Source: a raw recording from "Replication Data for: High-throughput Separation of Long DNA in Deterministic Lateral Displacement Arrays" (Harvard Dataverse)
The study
The authors pump purified, dye-stained DNA through PDMS micropillar arrays (deterministic lateral displacement, in which objects above a critical size are expected to be pushed sideways) and test how DNA length, concentration and flow speed affect its lateral position. There are no cells or enzymes; motion is passive transport.

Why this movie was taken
It is one of many recordings covering several DNA lengths, concentrations and pressures, made to measure lateral fluorescence distributions at array inlets and outlets. Here 5 kbp fragments at 32.7 µg/mL (the lower of two concentrations) are viewed at the outlet region at 2000 mbar, mean speed in the gaps about 16 mm/s. Sample was fed in along one side, next to DNA-free buffer. Pillar pitch is about 18 µm, gaps 2.8 µm, row shift 1/50. Grey is widefield fluorescence of intercalating YOYO dye; pillars are unstained. Flow is inferred to run bottom to top. 10x, 1.6 µm/pixel; 220 consecutive frames, 32.5 ms apart (31 ms exposure), 6.43–13.53 s of a 20 s recording. Flow start is unknown. Moving DNA is motion-blurred and pattern motion may be aliased. Contrast is fixed, gamma 0.7; brightness is not comparable between movies.

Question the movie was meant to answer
Where across the array width does 5 kbp DNA leave at this pressure, and is the stream steady over time?

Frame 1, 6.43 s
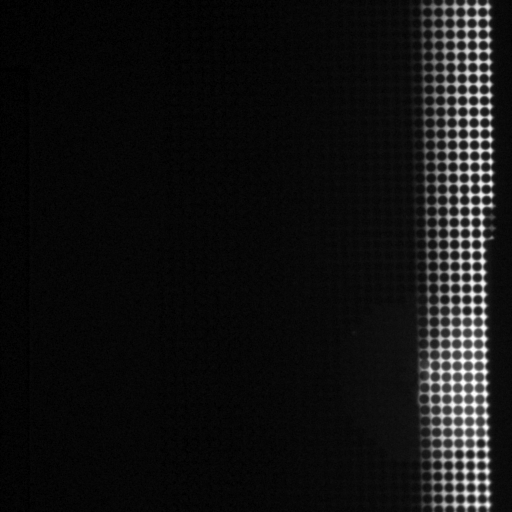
The system is a solution of dye-stained 5 kbp DNA pushed through a lattice of PDMS pillars beside a stream of clean buffer. YOYO fluorescence reports DNA in the channels, and the pillars stand out as unstained discs. Each row is offset by 1/50, so small objects should zigzag with the mean flow while objects above a critical size, roughly 0.6 µm by the usual empirical formula (PMC11853672), bump along the tilted columns. A relaxed 5 kbp coil is probably somewhat smaller than that, but strong shear could stretch it and crowding could make neighbours interact. The recording tests where the DNA leaves at this pressure, and whether that position holds.

The DNA now fills about six lanes along one edge of the array. It is densest beside that edge and thins lane by lane, to half about 85 µm away and to a tenth by about 120 µm, where nearly DNA-free buffer begins. The columns lean away from this edge in the inferred flow direction, so bumping would carry DNA inward, but without the inlet profile I cannot say how much displacement has occurred.

In a rounded upstream patch, the pillars look grey and a faint haze extends into the buffer side. Possibly pressure has lifted the lid there, letting DNA pass over the pillars; out-of-focus light is an alternative. One frame cannot show steadiness.

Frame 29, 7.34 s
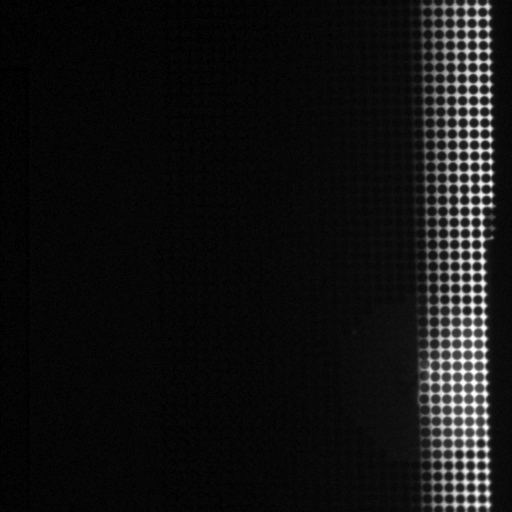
The DNA stream holds its lateral position over this 0.9 s: it still fills about six lanes beside the wall, with the same dense side and the same fade into buffer. At the stated flow speed, the fluid in view should have been replaced several times, so this is a steady state continually fed with new DNA. The stream is not stalled: very faint density ripples, about 0.1% of the signal and too weak to see by eye, pass from the upstream end to the downstream end at several millimetres per second. They confirm the inferred flow direction and probably reflect chance variation in how many molecules occupy each stretch.

The stream's half-density edge runs parallel to the wall to within a few micrometres away from the grey patch, while the columns drift inward by nearly one lane along the view. This suggests that most of the DNA is following the mean flow here rather than bumping, though less than one lane of drift keeps that tentative.

The upstream patch of grey pillars also stays put, which favours a fixed feature such as a lid gap over a passing cloud of DNA.

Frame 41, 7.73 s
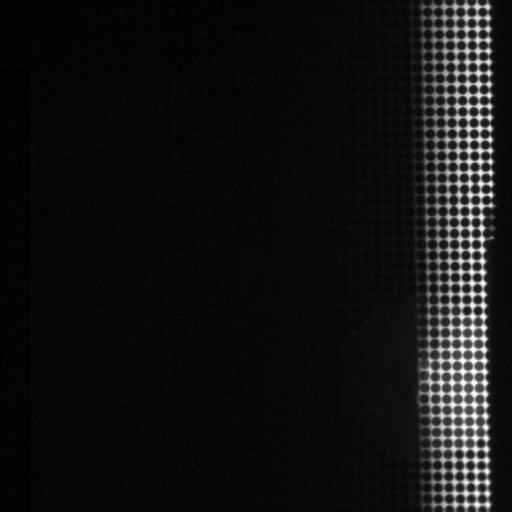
The DNA stream stays in place through this further 0.4 s: the same lanes carry DNA, with the densest part beside the wall and the same fade into buffer, and no visible wave of brighter or clumped DNA passes. The stated 16 mm/s applies to the narrow gaps; averaged over the open space, fluid moves at roughly 6 mm/s and should cross the view in about 0.15 s, so supply and outflow of DNA are probably balanced over two or three replacements.

The grey-pillar patch looks more like a local lid gap than stray light. Its border runs pillar by pillar, with fully dark pillars directly beside grey ones even in the densest lanes, whereas out-of-focus glow should fade smoothly. DNA probably occupies a thin layer over those pillars, where it would bypass the gaps that do the sorting.

A paler pillar at the stream's inner edge, near the middle of this patch, also persists unchanged. In recordings of this outlet at lower pressure, where the stream is wider, several pillars at this spot are pale and out of line. Damage or debris in the device therefore fits better than DNA carried past.

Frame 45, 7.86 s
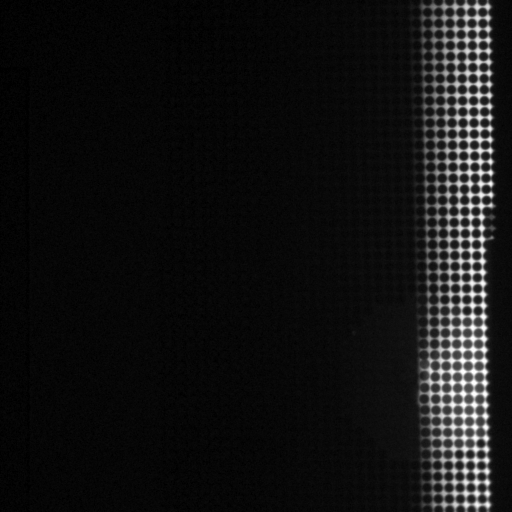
The DNA stream shows no visible change over this 0.13 s. The same lanes carry it, its inner edge stays put, and the paler pillars there persist. This interval covers roughly one replacement of the fluid, if the stated flow holds. Each exposure also averages DNA over about ten rows, so brief clumps or density waves could be smoothed out.

Within the suspected lid gap, the pillars are greyer beside the dense lanes and darker toward the buffer side. DNA above the pillars thus probably keeps much of the stream's lateral gradient. Downstream of the patch, the stream's half-density edge also lies as far from the wall as it does upstream, although its outer fringe is somewhat softer. Bypass there therefore does not strongly mix the lanes.

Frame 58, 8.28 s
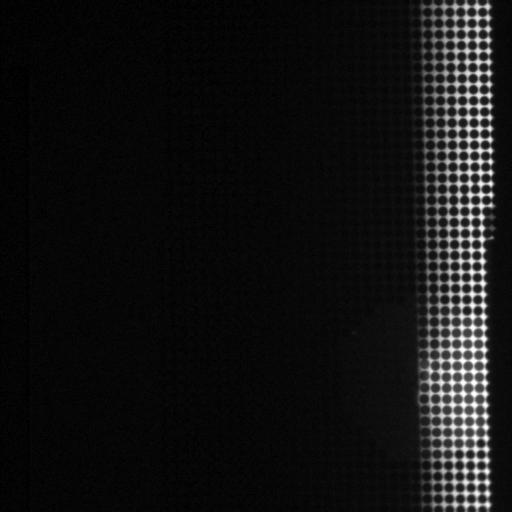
The DNA stream stays at steady state for another 0.4 s, about three fluid replacements at the stated flow. The DNA lanes, inner edge, grey-pillar patch and paler pillars all hold, with nothing beyond frame-to-frame flicker.

The wall itself offers a clue about transport. Midway along the view it steps outward, and a new column of pillars begins there as the older ones lean inward. The lane between that column and the wall has no direct upstream lane, yet it fills to about half its neighbour's level within four rows and to some 80% within six. DNA must therefore reach it sideways, with fluid crossing the column line. Strictly bumped DNA would stay with its own column and leave the new lane depleted, so this supports mostly zigzag motion. The flow near a wall is distorted, however, so that remains tentative.

The first pockets at the step hold little DNA, about a fifth of the level a few rows farther on. They are not simply shallow or blocked, because at 20 mbar the same pockets reach about nine-tenths of that level. At high speed, fluid entering them probably skims along pillar and wall surfaces, from which coils are held back.

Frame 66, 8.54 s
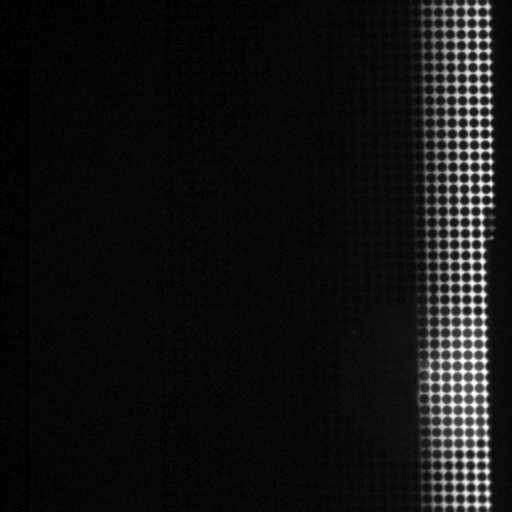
The DNA stream stays at steady state for another 0.26 s, nearly two fluid replacements at the stated flow. The same lanes carry DNA, the inner edge holds, and the grey-pillar patch and paler edge pillars persist, with only small frame-to-frame flicker. No pulse or lateral wandering of the stream is resolved, so its exit position is stable on this timescale.

The soft inner edge probably owes little to diffusion within this view. A 5 kbp coil, at an expected one to two µm²/s, would spread less than 1 µm during one transit of about 0.15 s, far less than the 18 µm pitch. Yet DNA concentration falls gradually over two or three lanes, perhaps a little more gently downstream. The blur was therefore probably inherited from upstream, or arises from flow carrying DNA across lanes; gap bypass under the suspected raised lid could also contribute. The frames cannot separate these.

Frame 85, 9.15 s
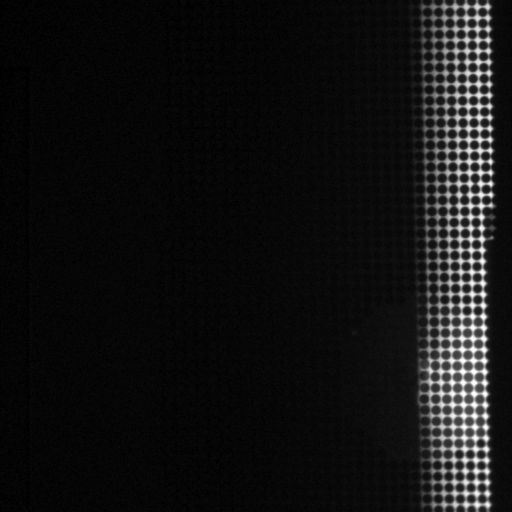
The DNA stream remains at steady state for another 0.6 s, about four fluid replacements at the stated flow. The same lanes carry DNA, the inner edge stays put, and each grey or dark pillar at the border of the suspected lid gap keeps its shade, so the gap is not visibly growing or closing.

This stability fits what is expected of short DNA at this concentration. Scaling from longer DNA, a 5 kbp coil should relax in a few milliseconds, while shear in the gaps averages several thousand to ten thousand per second, so coils are probably stretched there and partly recoil in the pores. In other work, 48.5 kbp λ DNA at 400 µg/mL, about four times its overlap concentration, forms travelling concentration waves in pillar arrays (PMC10893274). The overlap concentration implied there is about 100 µg/mL, and it should be higher for shorter DNA. At 32.7 µg/mL these coils are therefore probably at least several-fold below overlap, leaving little elastic coupling between neighbours. No such wave is resolved here, though fast ones could be blurred within an exposure.

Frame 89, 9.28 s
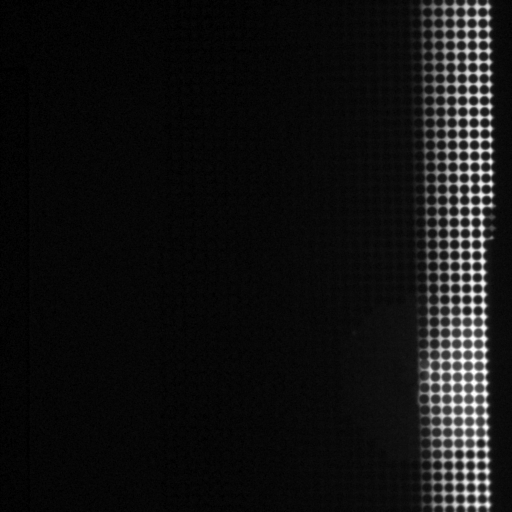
The DNA stream stays at steady state over this 0.13 s, roughly one fluid replacement at the stated flow. The lanes, inner edge and paler edge pillars all hold, and brightness varies only by flicker.

The buffer side of the rounded patch belongs to the same defect. Its outline again steps pillar by pillar, with dark pillars just outside. Within it the haze is nearly even, and pillar tops are no darker than the pores. Signal there therefore does not scale with fluid depth; it may come from DNA stuck on the pillar tops and lid, or from light scattered in the gap. Trapped air or blocked fluid is less likely, because at lower pressures in this same outlet the wider DNA stream extends into the inner part of this region.

Within the patch the stream ends more abruptly, and its half-density edge lies about 15 µm nearer the buffer than it does upstream or downstream. A raised lid would lower the local resistance and draw flow toward the patch's middle, which could pull the DNA edge inward. This stretch is a poor place to judge sorting.

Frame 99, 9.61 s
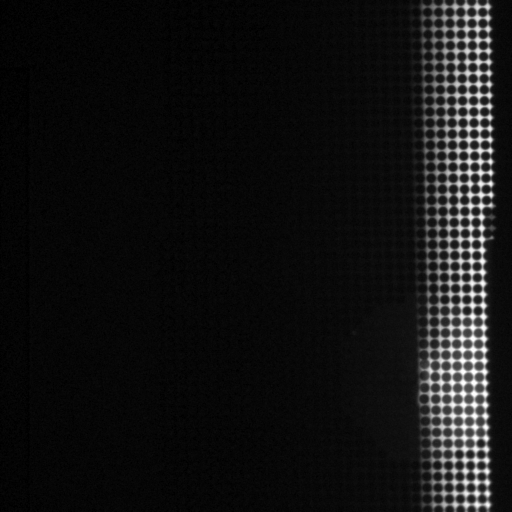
The DNA stream stays at steady state for another 0.33 s, about two fluid replacements at the stated flow. Its lanes, inner edge and the shading of each grey pillar hold, with only frame-to-frame flicker.

Where the stream borders the hazy buffer-side patch, a thin rim of DNA signal hugs the outer side of a few edge pillars and then stops abruptly, without moving. It lies beside the pillars that lower-pressure recordings show to be pale and out of line, near the centre of the patch. The rim probably marks DNA held at, or guided around, this damaged spot. Pinned air is less likely, because DNA passes through the same place when the stream is wider at lower pressure.

The paler edge pillars do not dim visibly either. Stuck DNA under steady illumination should eventually photobleach, whereas a flowing layer would be renewed, but the bleaching rate here is unknown and the interval is short, so neither explanation is excluded.

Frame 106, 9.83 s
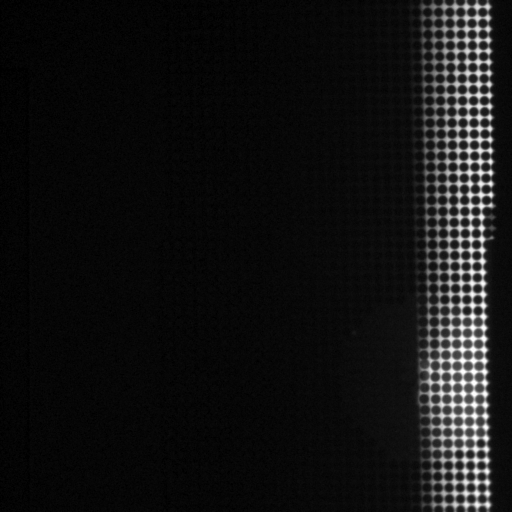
The DNA stream stays at steady state for another 0.22 s, about one and a half fluid replacements at the stated flow. The same lanes carry DNA, densest beside the wall, and the inner edge, thin rim and paler edge pillars all hold, with only frame-to-frame flicker.

Aliasing is unlikely to be creating this apparent stillness. The camera collects light for about 31 of every 32.5 ms, so a density wave moving at the stated speed would be smeared along the flow rather than frozen in place. The side-to-side DNA profile survives that averaging, so its constancy probably reflects a truly stable mean stream, although faster fluctuations remain hidden.

The suspected lid gap also shows no pulsing: the same dark pillars still border the same grey ones, so both the pressure and the lid's deformation are probably steady. Pressure does seem to open the gap. In the dense lanes, grey pillar tops here carry about 15% of the neighbouring pores' signal, against about 6% at 20 mbar and a constant 4% outside the patch. A small core near the damaged pillars is bright at every pressure, so pressure is probably widening an existing bonding defect.

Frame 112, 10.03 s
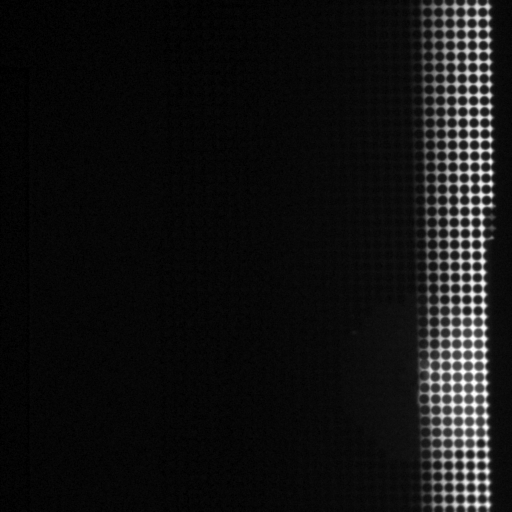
The DNA stream stays at steady state for another 0.20 s, a little over one fluid replacement at the stated flow. The same lanes carry DNA, its inner edge holds, and the grey pillars and thin rim keep their shades, with no change beyond frame-to-frame flicker.

This calm is expected from the fluid itself. At about 16 mm/s through 2.8 µm gaps in a watery buffer, the Reynolds number is only about 0.05, so inertia cannot make the flow unsteady. Under constant pressure, instability would probably have to come from elastic stress in stretched DNA. Individual coils may well be stretched in the gaps, since shear probably outpaces their relaxation, but any collective stress is apparently too weak at this concentration to shift the averaged stream visibly. Stretching of single molecules is not resolved here, so that part remains inference.

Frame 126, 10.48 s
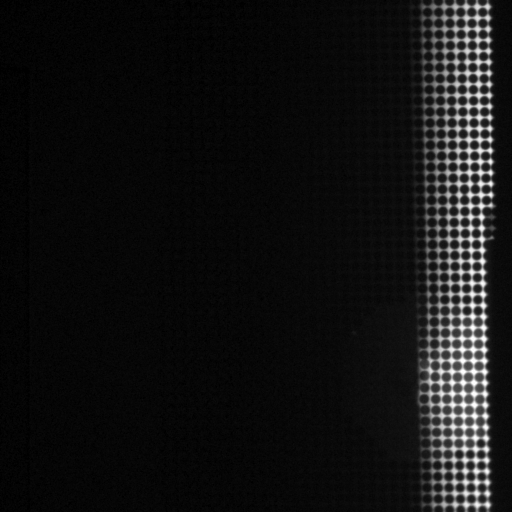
The DNA stream stays at steady state for another 0.45 s, about three fluid replacements at the stated flow. The same lanes carry DNA, densest beside the wall, while the inner edge, grey pillars, thin rim and paler edge pillars hold through only frame-to-frame flicker. The exit position therefore remains stable, with no visible sign of clogging or a shift in the balance between DNA and buffer streams.

Within the stream, the pores look brighter than the gaps, but this does not show that DNA is collecting in the pores. A 2.8 µm gap spans less than two camera pixels, so light from the dark pillars' edges blurs into it and lowers its apparent signal. Coils that stretch in the gaps and recoil in the pores could still change local density slightly, but this recording cannot resolve that. The lane-to-lane profile is the safer readout, because each lane shares the same geometry.

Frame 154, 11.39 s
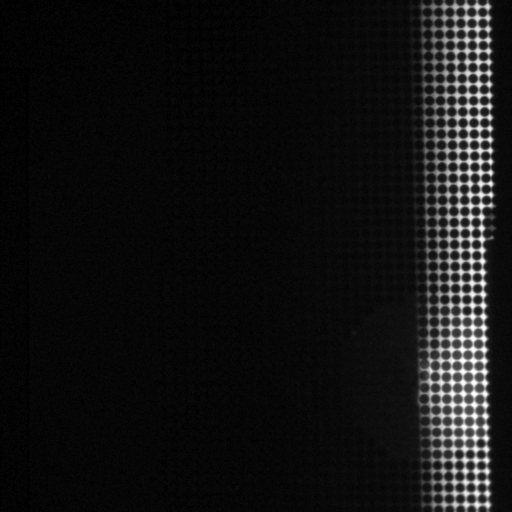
The DNA stream stays at steady state for another 0.9 s, about six fluid replacements at the stated flow. The lanes, inner edge, grey pillars, thin rim and paler edge pillars all keep their places and shades, with changes no larger than frame-to-frame flicker.

The stable profile also bears on sorting. The columns lean away from this wall, so DNA bumping all the way from an inlet on this side would have left the wall lanes depleted by the outlet. Instead, the lanes beside the wall remain the densest, so most 5 kbp DNA is probably zigzagging with the mean flow. In recordings of this outlet at 20 and 50 mbar, by contrast, the densest lane lies a few lanes in from the wall and the band is roughly twice as wide. Slower flow gives diffusion more time to spread the band, so that difference alone does not prove bumping at low speed. The reading still relies on the sample having entered along this wall.

The faint signal outlining pillars far into the buffer could come from a displaced minority of DNA, but scattered light is equally plausible. Unbound YOYO is a weaker candidate because it barely fluoresces away from DNA.

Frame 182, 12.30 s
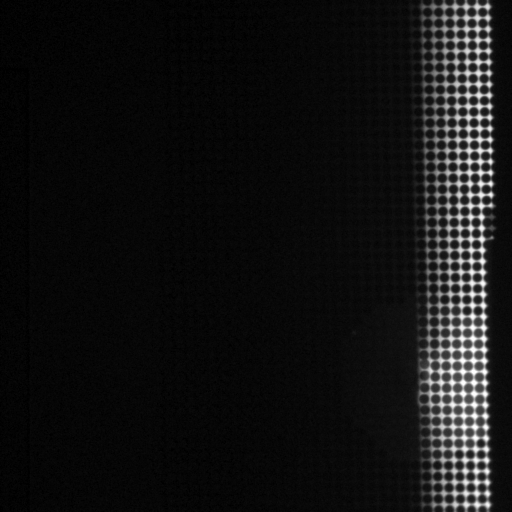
The DNA stream stays at steady state for another 0.9 s, about six fluid replacements at the stated flow. The same lanes carry DNA, densest beside the wall, and the inner edge, thin rim and each grey or dark pillar at the suspected lid gap hold through frame-to-frame flicker.

The spacing of the gaps matters for molecular shape. At about 6 mm/s overall, a DNA molecule meets a new gap roughly every 3 ms, similar to its expected relaxation time of a few milliseconds. Coils may therefore recoil only partly between gaps and stay somewhat elongated along the flow. Being slimmer across it could help them slip through with the zigzag flow, consistent with the dense wall lanes, but molecular shape is not resolved here.

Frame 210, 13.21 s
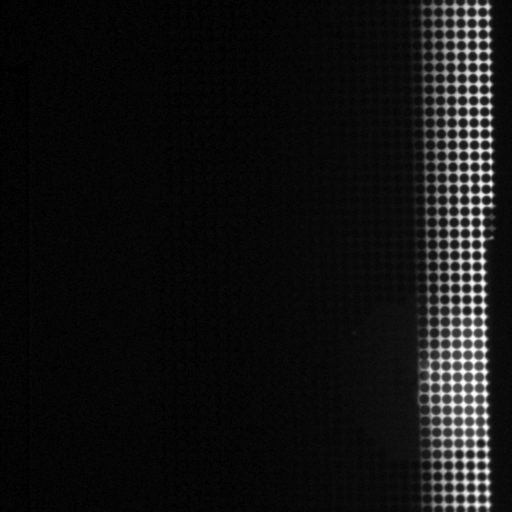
The DNA stream stays at steady state for another 0.9 s, about six fluid replacements at the stated flow, with every lane, the inner edge and each grey or pale pillar unchanged beyond flicker. Across the sampled 6.8 s, some 45 replacements, the stream has neither wandered nor thinned: its centre holds to about 0.1 µm and its brightness to about 0.2%.

The 5 kbp DNA therefore leaves in a stable band beside the wall, densest there, falling to half at about 85 µm and to a tenth at about 120 µm. That position suits coils that mostly zigzag with the mean flow, but only an inlet profile could rule out modest displacement. Downstream of the grey-pillar patch is the safer place to measure the band. The half-density edge there regains the distance from the wall that it has upstream of the patch, so little of the disturbance persists.

The lack of dimming favours continual renewal of the DNA, though a low bleaching rate would look the same. The patch is probably a pressure-widened bonding defect around damaged pillars; the thin rim remains less certain.

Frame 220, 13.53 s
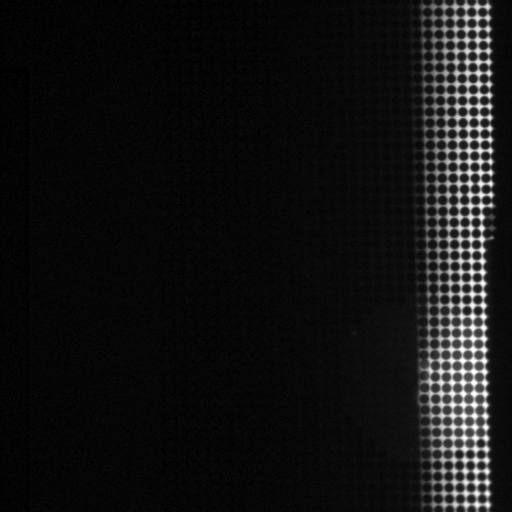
The DNA stream stays at steady state through the last 0.3 s, about two fluid replacements at the stated flow. The same lanes carry DNA, densest beside the wall, and the inner edge, thin rim and each grey or dark pillar at the border of the suspected lid gap hold, with no visible change beyond flicker.

Over the full 7.1 s, the 5 kbp DNA therefore occupies one steady band at the outlet. That is what dilute, short coils mostly following the mean flow should do, with too little coupling between molecules to generate visible waves. Only the dim pockets at the wall step have changed slowly, with spots inside them brightening or fading by 10 to 20% over seconds. Exchange with the stream is probably sluggish there, and this does not reach the neighbouring lanes.

Two limits remain: the brightest pores, mainly in the grey-pillar patch, reach display white, so small concentration changes there could be hidden, and slow drift or fouling over minutes is untested. The matching inlet profile would settle how far the band has shifted, and the higher-concentration recordings would test whether crowding destabilises it.

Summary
YOYO-stained 5 kbp DNA is pumped through tilted pillar columns beside DNA-free buffer. Coils smaller than the array's critical size should zigzag with the mean flow, while larger objects should bump along the columns. From 6.43 to 13.53 s, DNA filled about six lanes along one wall, densest beside it and thinning lane by lane toward the buffer. At the stated speed the fluid in view would have been replaced about 45 times, yet the stream shows no wandering, visible pulses, clogging or dimming. DNA is nevertheless moving: ripples of about 0.1%, too faint to see by eye, travel downstream at several millimetres per second, which confirms the inferred flow direction. Known physics fits this calm: inertia is negligible, and at this concentration the coils probably couple weakly. The dense wall lanes, and a stream edge that follows the wall rather than the columns, suggest mostly zigzag transport, even if shear stretches individual coils. A rounded upstream patch with grey pillars, a thin rim and paler edge pillars stayed fixed; it is probably a bonding defect that pressure widens.

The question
The movie answers this largely. At 2000 mbar, 5 kbp DNA leaves beside the wall, falling to half its density about 85 µm away and to a tenth by about 120 µm. Its centre stays within about 0.1 µm and its brightness within about 0.2% over 7.1 s, so the stream is steady. Changes within one 31 ms exposure, or over minutes, remain untested. The downstream stretch is the safer place to measure, because the patch shifts the edge about 15 µm toward the buffer locally. Without an inlet profile, the movie cannot show how far DNA was displaced. Little bumping is likely, provided the sample entered along this wall. In recordings of the same outlet at 20 and 50 mbar the band is roughly twice as wide and densest a few lanes in from the wall; diffusion during the slower transit, or a different inlet split, could contribute to that.

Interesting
1. Grey pillars in a sharply bounded patch suggest that DNA flows over their tops, bypassing the sorting gaps. In the dense lanes their signal is about 15% of the pores' here but about 6% at 20 mbar, so pressure probably lifts the lid. Pillars near the patch's centre are pale and out of line in the lower-pressure recordings, suggesting damage or debris that prevented bonding. Confidence in a pressure-widened defect is fairly high; its origin is a guess. Confocal sections and brightfield imaging would test it.

2. The lane that begins at the wall step has no direct upstream lane, yet it fills to some 80% of its neighbour within six rows. DNA probably crosses the column line with the fluid, as zigzag motion requires. The first pockets, however, hold only a fifth of the level just downstream, against nine-tenths at 20 mbar, so DNA enters them less readily at high speed. Coils held back from the pillar and wall surfaces could explain this. Confidence is moderate, because flow near walls is distorted. Tracking small beads and single DNA molecules there would test it.

3. Faint signal outlines pillars far into the buffer. It could be a small displaced DNA population, DNA stuck to PDMS, or scattered light. Confidence in any of these is low. A buffer flush would remove free DNA, a dye-only run would check for unbound YOYO, and DNase should remove accessible stuck DNA.

